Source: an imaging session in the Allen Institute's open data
# Inhibitory neurons in visual cortex keep track of which stripes are black

Inhibitory neurons are often pictured as averagers, which pool the activity of their neighbours and lose the details of the image. To such a cell, a screen of horizontal stripes should look much the same after black and white are swapped. In the primary visual cortex of this mouse, half of the inhibitory neurons told the two apart. They did so for as long as the stripes stood on the screen.

Vertical stripes were another matter. Fewer cells told their two versions apart, and the preferences they showed at rest tended to reverse when the mouse ran. A plausible but untested explanation is that these neurons follow the position of light and dark on the retina, closely enough to betray the sideways movements of the eye.

## The circuit and the experiment

The upper layers of visual cortex contain several families of inhibitory neuron. From other work, parvalbumin (PV) cells inhibit the bodies of excitatory cells, and somatostatin (SST) cells inhibit their dendrites. VIP cells mainly inhibit SST cells, and neurogliaform cells spread a slow inhibition, especially in layer 1. Here all families were labelled together with the calcium indicator jGCaMP8s, so every assignment of a cell to a family below is a guess.

The recording covers 457 cell bodies with a clear signal in one four-month-old female mouse. They lay in a column 400 µm wide, at eight depths from 40 to 328 µm, roughly layer 1 to the border of layer 4. Each was sampled 9.5 times a second. Activity is given as ΔF/F, the percentage by which fluorescence exceeds a cell's baseline, and differences are given in percentage points. Population averages omit two cells with outsized values.

The session was the 15-minute opening stage of training on a change-detection task. The head-fixed mouse stood on a wheel, facing a motionless grating. Every 6 to 12 s the grating switched between vertical and horizontal, 123 times in all. A drop of water followed about 0.13 s later, whatever the mouse did.

Each orientation came in two versions, half a turn apart. The published protocol puts a black-white edge at the centre of the screen (Groblewski et al., 2020, PMC7324787), so half a turn swaps black and white. I call this difference polarity. The swap is inferred from that description, and the names vertical and horizontal follow the usual convention for the logged angles.

## Half of the cells hold the polarity of a still image

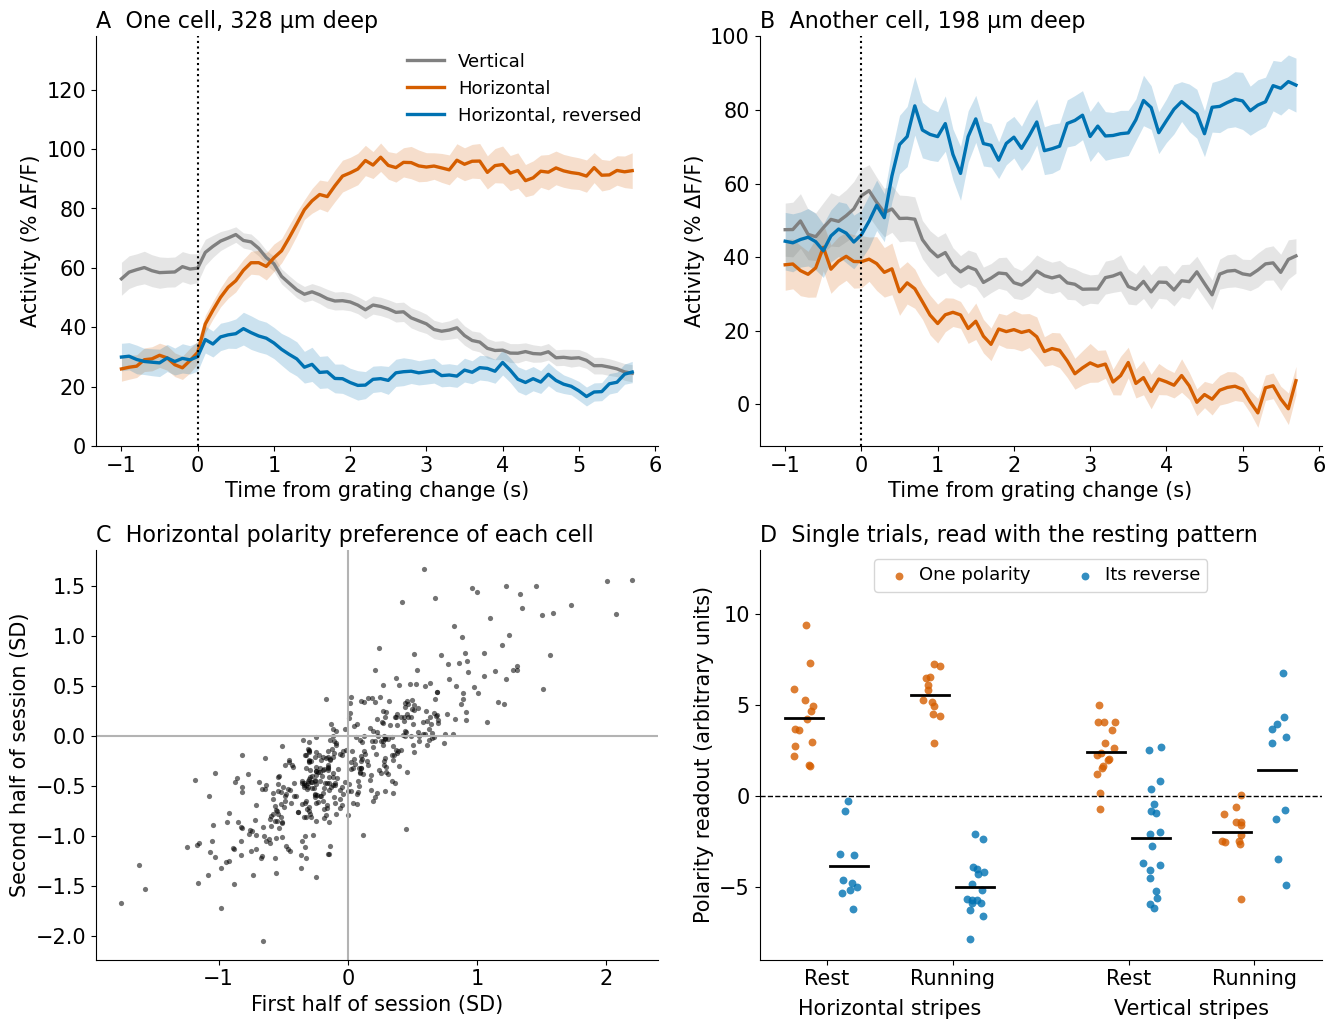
Panels A and B show two clear examples, averaged over trials. The first cell climbs to a high plateau under one horizontal grating and stays low under its reverse. The second prefers the reverse, and the other polarity drives it steadily down.

Between 3 and 5.5 s after a change, 241 of the 457 cells (53%) distinguished the two horizontal gratings, after allowing for movement, licking and slow drift. With the labels shuffled, typically none did. Of these cells, 95 preferred one polarity and 146 the other, an imbalance due mostly to a shift shared by all cells. The population identified the polarity on 60 of 61 trials that had been held out from fitting the readout.

Polarity mattered about as much as orientation, the feature this cortex is known for. A similar number of cells, 229, distinguished vertical from horizontal. Among responsive cells, the median difference between one vertical and one horizontal grating was about 20 points, against 22 points for polarity. Of the polarity cells, 126 had no detectable orientation preference, so averaging over the two polarities would have made them look untuned.

The preferences lasted through the session (panel C, in units of each cell's standard deviation). Across cells, polarity preference correlated at 0.84 between the two halves, and orientation preference at 0.77. The whole population shifted somewhat towards one polarity in the second half. Even so, 111 of the 119 cells with a clear early preference kept its sign.

The signal was strongest in the cell bodies. The mesh of labelled fibres around each cell, the neuropil, carried a version about a fifth as large, and subtracting it entirely left as many polarity cells. The cells formed no map: those within 50 µm of each other across the cortex shared a preference 50% of the time, and cells more than 200 µm apart 52% of the time. Stray screen light or movement of the brain would hardly push intermingled cells in opposite directions.

The probable mechanism is biased pooling. The retina splits the image into channels for light and for dark, and many excitatory cortical cells keep that distinction. An inhibitory cell that samples these inputs unevenly will inherit a preference for light or dark at a particular place. Opposite biases in neighbouring cells would largely cancel in the neuropil, as observed.

## Running upsets the preferences for vertical stripes only

Over the whole session, just one cell distinguished the two vertical gratings, against 241 for the horizontal pair. At first sight the two vertical images might have been identical on the screen. The mouse's behaviour shows otherwise (panel D above; each dot is a trial).

When the mouse was at rest, with the wheel averaging under 2 cm/s, the population identified vertical polarity on 29 of 34 trials (85%; p < 0.001 against shuffles), and 55 individual cells carried the signal. When the mouse moved, the sustained signal became unreliable (14 of 28 trials), but polarity was not lost. When a change found the mouse running, the first 0.6 s of the response still identified it on 29 of 36 trials.

Running tended to reverse the sustained preferences. Above 5 cm/s, the resting pattern gave the wrong answer on 17 of 22 trials, and preferences correlated at −0.50 with those at rest (p ≈ 0.02), most clearly in the long runs early in the session. For horizontal stripes the resting pattern was right on all 24 resting and all 28 running trials, and the signal was about 1.6 times larger during movement.

Geometry offers an explanation. Head-fixed mice make rapid eye movements almost entirely along the horizontal axis (Zahler et al., 2021, PMC8747496). A sideways shift slides horizontal stripes along their own length and leaves the retinal image nearly unchanged. The same shift carries vertical stripes across a cell's receptive field, replacing white with black. If running displaces the eye by about a stripe's width, a cell faithful to the retina will swap its preference, and the two states will cancel over the session.

This remains a hypothesis. Eye position was not available, and I split the trials by movement only after seeing the asymmetry. It does make a firm prediction: trials with the same gaze direction should show the same preferences, whether the mouse rests or runs.

## The signal lasts for seconds while its pattern changes

A motionless image might be expected to fade from the cortex. Here the population identified horizontal polarity on 89% of trials by 0.2 s, and the differences in fluorescence then went on growing. The sustained pattern took about 1.3 s to reach half of its final size, and was still rising at 5.5 s.

Calcium accumulates slowly and could account for most of this rise. In firing estimated from the fluorescence, the difference was largest in the first half second and then held roughly level. The signal therefore persists, but it need not strengthen.

Its distribution across cells did change. Among the 69 most clearly selective, the fastest tenth reached half of their preference within 0.3 s, and the slowest tenth needed 2.5 s or more. Preferences in the first half second only partly resembled the later ones (correlation 0.42), so the late pattern is more than an enlarged copy of the early one. In other work, PV cells, VIP cells and some SST cells increased their responses over 10 s of a drifting grating, while other SST cells declined (Heintz et al., 2022, PMC8873261). Such opposite forms of adaptation could pass the signal from some cells to others.

When vertical stripes replaced the horizontal ones, the pattern fell by half in about 0.8 s, but a trace remained. Five seconds later the fluorescence still revealed which horizontal grating had gone before, on 54 of 62 trials (87%). It could not predict which would come next (39%), which argues against slow drift as the cause.

The early part of this trace looks like fading calcium. At 2 to 3 s, 54 of the 60 polarity cells that carried it still had their original sign, while six had reversed, becoming more active after the grating they did not prefer. By 5 s the trace rested on few cells, was undetectable in estimated firing, and no longer resembled the original pattern (correlation −0.02). My guess is that it mixes lingering calcium with a negative afterimage, left by adaptation in the retina or cortex.

## Deep and superficial cells see the gratings differently

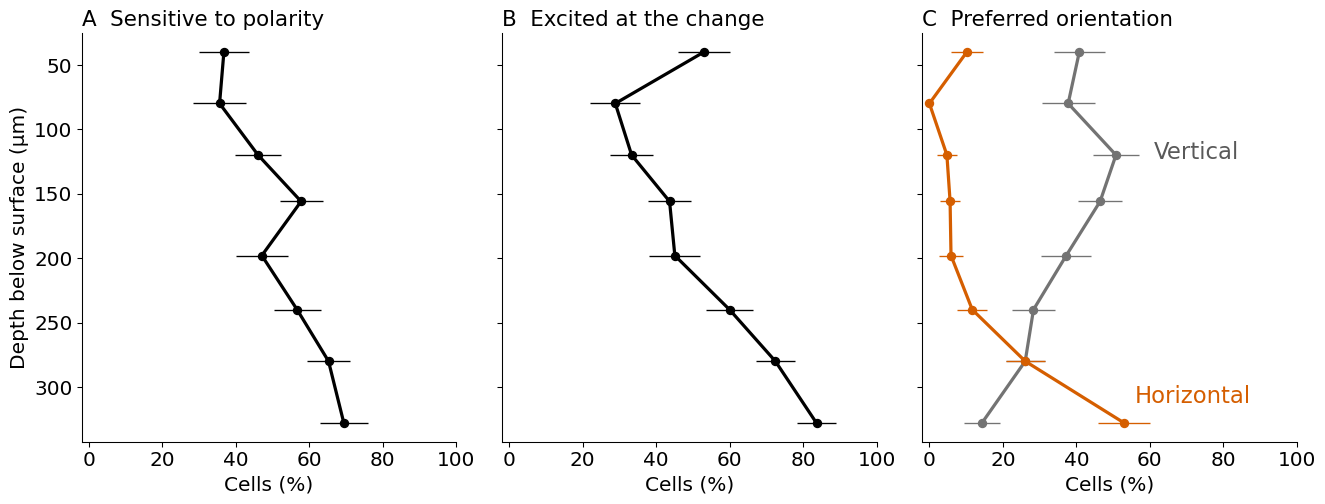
Polarity cells made up 37% of the population at 40 µm and 69% at 328 µm (panel A; bars are standard errors). The gradient was as steep among only the cleanest signals, so image quality does not explain it. The brief response to a change also grew more common with depth, from 29% of cells at 80 µm to 84% at 328 µm (panel B). The most superficial cells broke that trend, with 53% responding.

Orientation preference reversed along the way (panel C). Above 200 µm, 121 cells were more active under vertical stripes and only 15 under horizontal ones. At 328 µm, 26 preferred horizontal and 7 vertical. The gradient appeared in both halves of the session. Part of the superficial bias was a shift shared by the whole population; without it, the upper counts were a less extreme 88 to 35.

The deep cells lie closest to the main input from the thalamus, which may explain their brisk responses and their hold on polarity, though the mix of families also changes with depth. The reversal is harder to explain. One guess is that deep cells, steadily driven by a horizontal image that stays put on the retina, inhibit the cells above them. Another is that eye movements keep refreshing vertical stripes, and that superficial cells favour such renewed input. The second would make their apparent orientation preference partly a product of behaviour. The deep result rests mainly on one plane of 49 cells.

## Inhibition sinks when the mouse is completely still

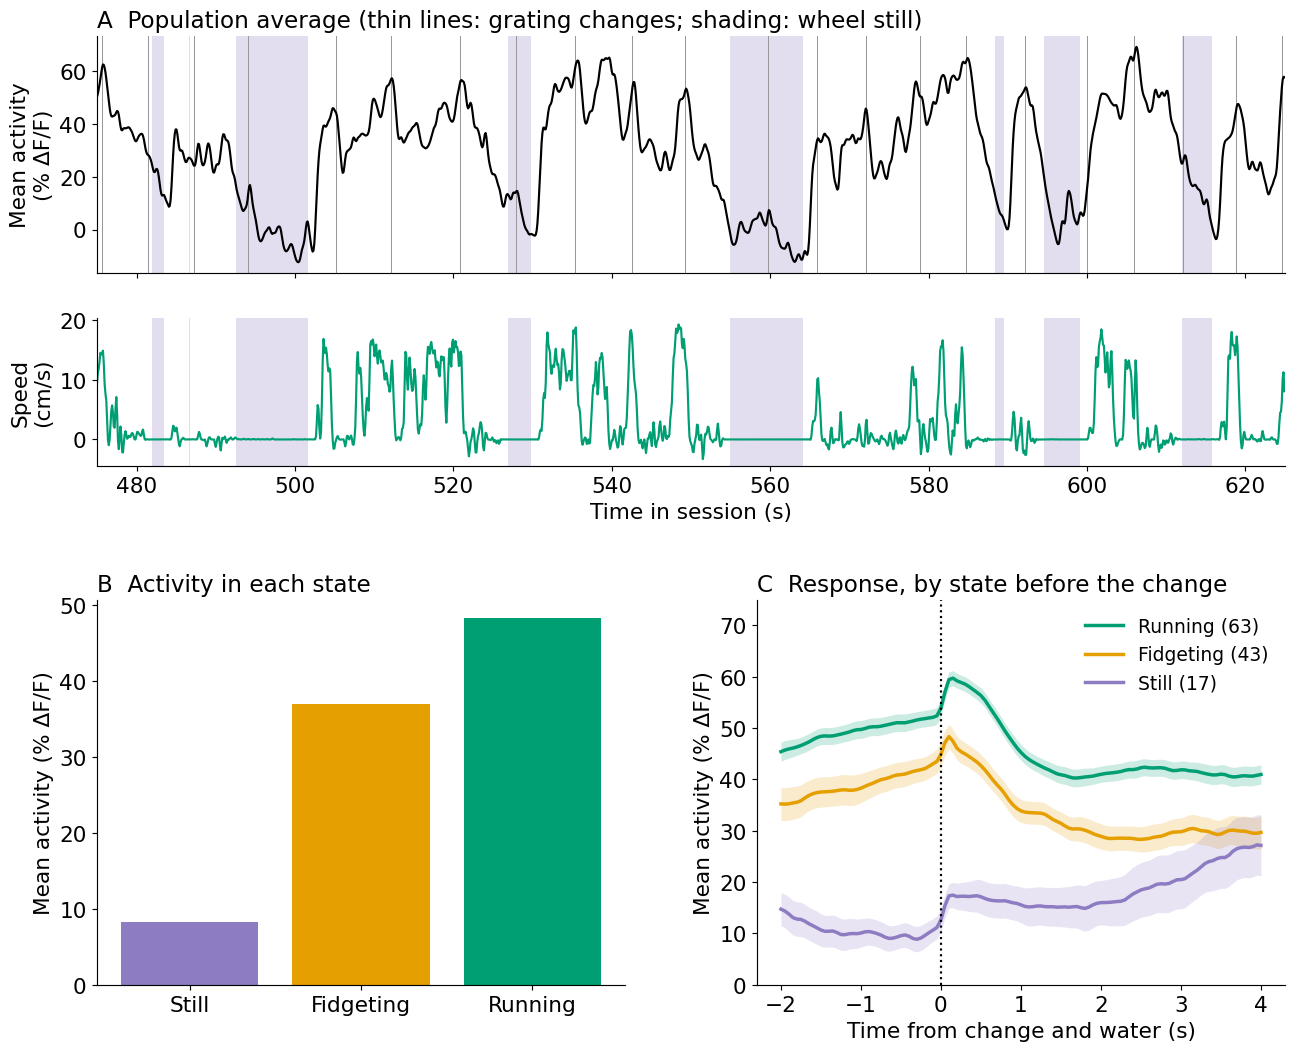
The visual signals rode on a much larger shared tide (panel A). One common fluctuation accounted for 38% of the variance in activity. Compared with stillness, running raised activity in 411 cells (90%) and lowered it in five.

Most of that rise did not require running. Mean activity was 8% ΔF/F when the wheel was completely still, 37% when the mouse fidgeted at under 5 cm/s, usually around bouts of licking, and 48% when it ran (panel B). Fidgeting thus brought the cells nearly three quarters of the way. Activity drained away over several seconds, from 44% within a second of movement to 15% at 2 to 3 s and 4% beyond 6 s. This slow course fits a change in brain state better than a mechanical artefact, and 92% of cells were still brighter in running after the entire neuropil signal was subtracted.

Locomotion is known to recruit PV, SST and VIP cells alike during visual stimulation (Pakan et al., 2016, PMC5030095). Arousal signals such as acetylcholine, together with stronger local excitation, are the probable cause. Some inhibitory subtypes are known to favour quiet states (Bugeon et al., 2022, PMC9279161), so their near absence here is notable. The ever-present grating may have masked them.

Stillness also marked lapses in behaviour. The mouse licked within 1.5 s of only 3 of the 17 changes that found it still, against 85 of the other 106. Yet the cells registered those changes. Their brief response was 7.7 points in stillness and 7.4 in running, though only 4.0 in fidgeting (panel C). The population identified the new orientation on all 17 still trials, and on all 35 trials without a prompt lick. When the mouse let a drop wait, the visual information was present in these cells.

## A change and its reward leave most cells quieter

Each change produced a burst that began within about 50 ms and peaked near 0.1 s, ahead of the water. About half of the cells took part, or two in five after allowing for activity that was already climbing. A running mouse then halved its speed by 0.34 s, and licking typically began at 0.53 s.

The larger event came afterwards. Between 1 and 2.5 s, 280 cells (61%) fell below their level before the change, and mean activity dropped from 42 to 34% ΔF/F. Braking is not a sufficient explanation. The drop was 10 points when the mouse had only been fidgeting and had no run to stop, and 9 points when it had been running. In an active mouse, it was 11 points with prompt licking and 5 without, yet bouts of licking begun between changes lowered similarly high activity by only 1 point. The drop was absent when the mouse was still and activity was already low.

Reward activates most VIP cells across the cortex during early learning of an auditory task (Szadai et al., 2022, PMC9683790). In this mixed population only 58 cells (13%) rose during the drinking period, 32 of them in the shallowest and deepest planes. They rose even when the mouse did not lick, so they were not reporting consumption. The widespread drop may reflect a withdrawal of arousal-related drive once the mouse has its water. Because every change came with water, visual suppression and reward cannot be fully separated.

There was little sign of learning over the 15 minutes. The drop was 7, 8 and 8 points in successive thirds, and the delay to lick did not shorten. The initial burst shrank from 9 points to 4 and then 5, which could be habituation or a change of state. The mouse braked at the very first grating, before any water had come, so braking is no evidence of a learned association.

## One cell in eight is held down by the gratings

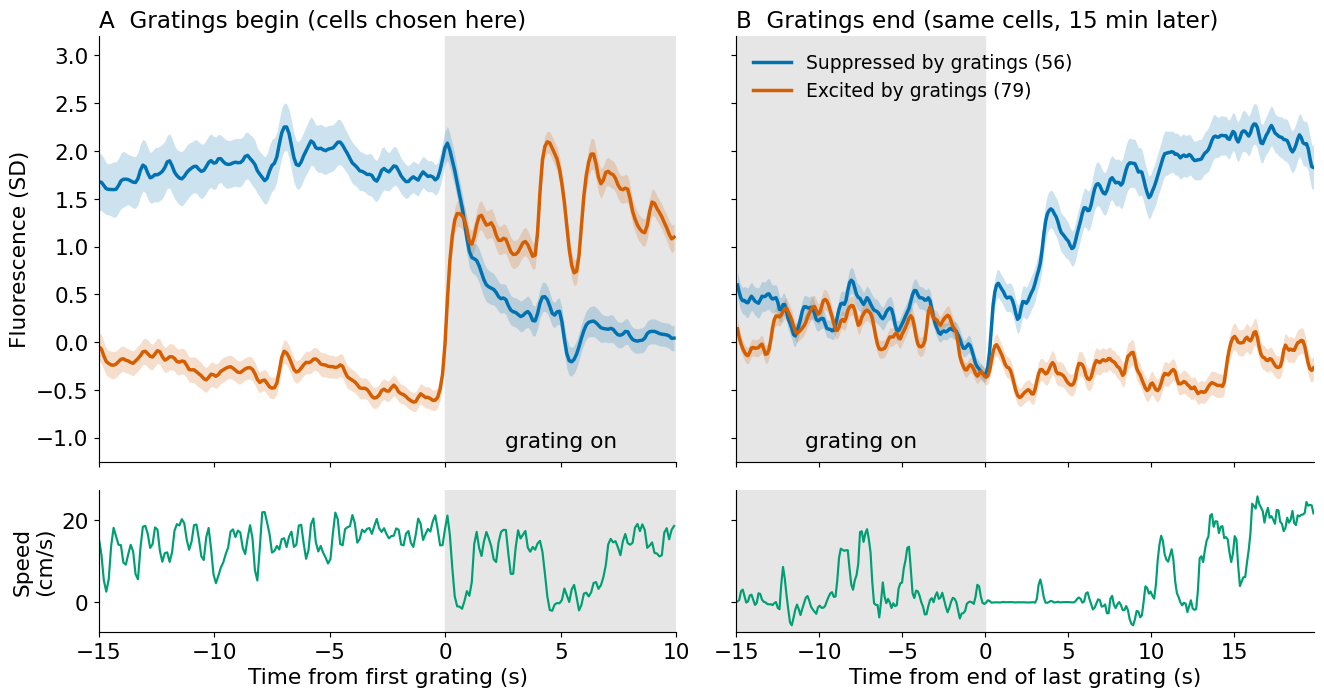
The recording includes about 20 s without a grating at each end, when the screen was presumably blank. When the first grating appeared, 56 cells (12%) dimmed by more than one standard deviation of their usual fluctuation, a median loss of 26% of their fluorescence. Another 79 brightened by the same criterion (panel A).

The end of the session gave an independent test. When the last grating vanished, 53 of the 56 suppressed cells brightened again, compared with about half of the other cells (panel B). Their median gain was 24%, and it developed over some ten seconds. Running contributed late in that period, but 41 of the 56 had risen before the mouse set off, against 35% of the others. Only one of these cells lay in the shallowest plane.

High-contrast gratings are known to suppress VIP cells, whose contrast preference is complementary to that of SST cells (Millman et al., 2020, PMC7591255). Large gratings also suppress the related Sncg cells (Bugeon et al., 2022). The suppressed group may belong to these families, held down by grating-driven SST cells. Running excited the suppressed and the excited groups about equally, so the two are opposed in their response to the image and united in their response to arousal.

Without a grating, cells that shared a polarity preference were barely more correlated than cells with opposite preferences. With only half a minute of such activity, much of it during running, this is tentative. It suggests that the polarity groups are assembled by the image and do not act as standing teams.

## What this circuit appears to do

In this one mouse, the activity of inhibitory cells in the upper cortex had two separable aspects. Its overall level followed the animal, rising with small movements and falling in stillness and after rewarded changes. Its distribution across cells followed the image, down to which stripes were black, and stayed distinct for as long as the image stayed. Excitatory cells were not recorded, so the consequence for them is a guess. Inhibition that persists against an unchanging pattern could cancel what has already been seen, leaving the cortex most responsive to whatever changes next.

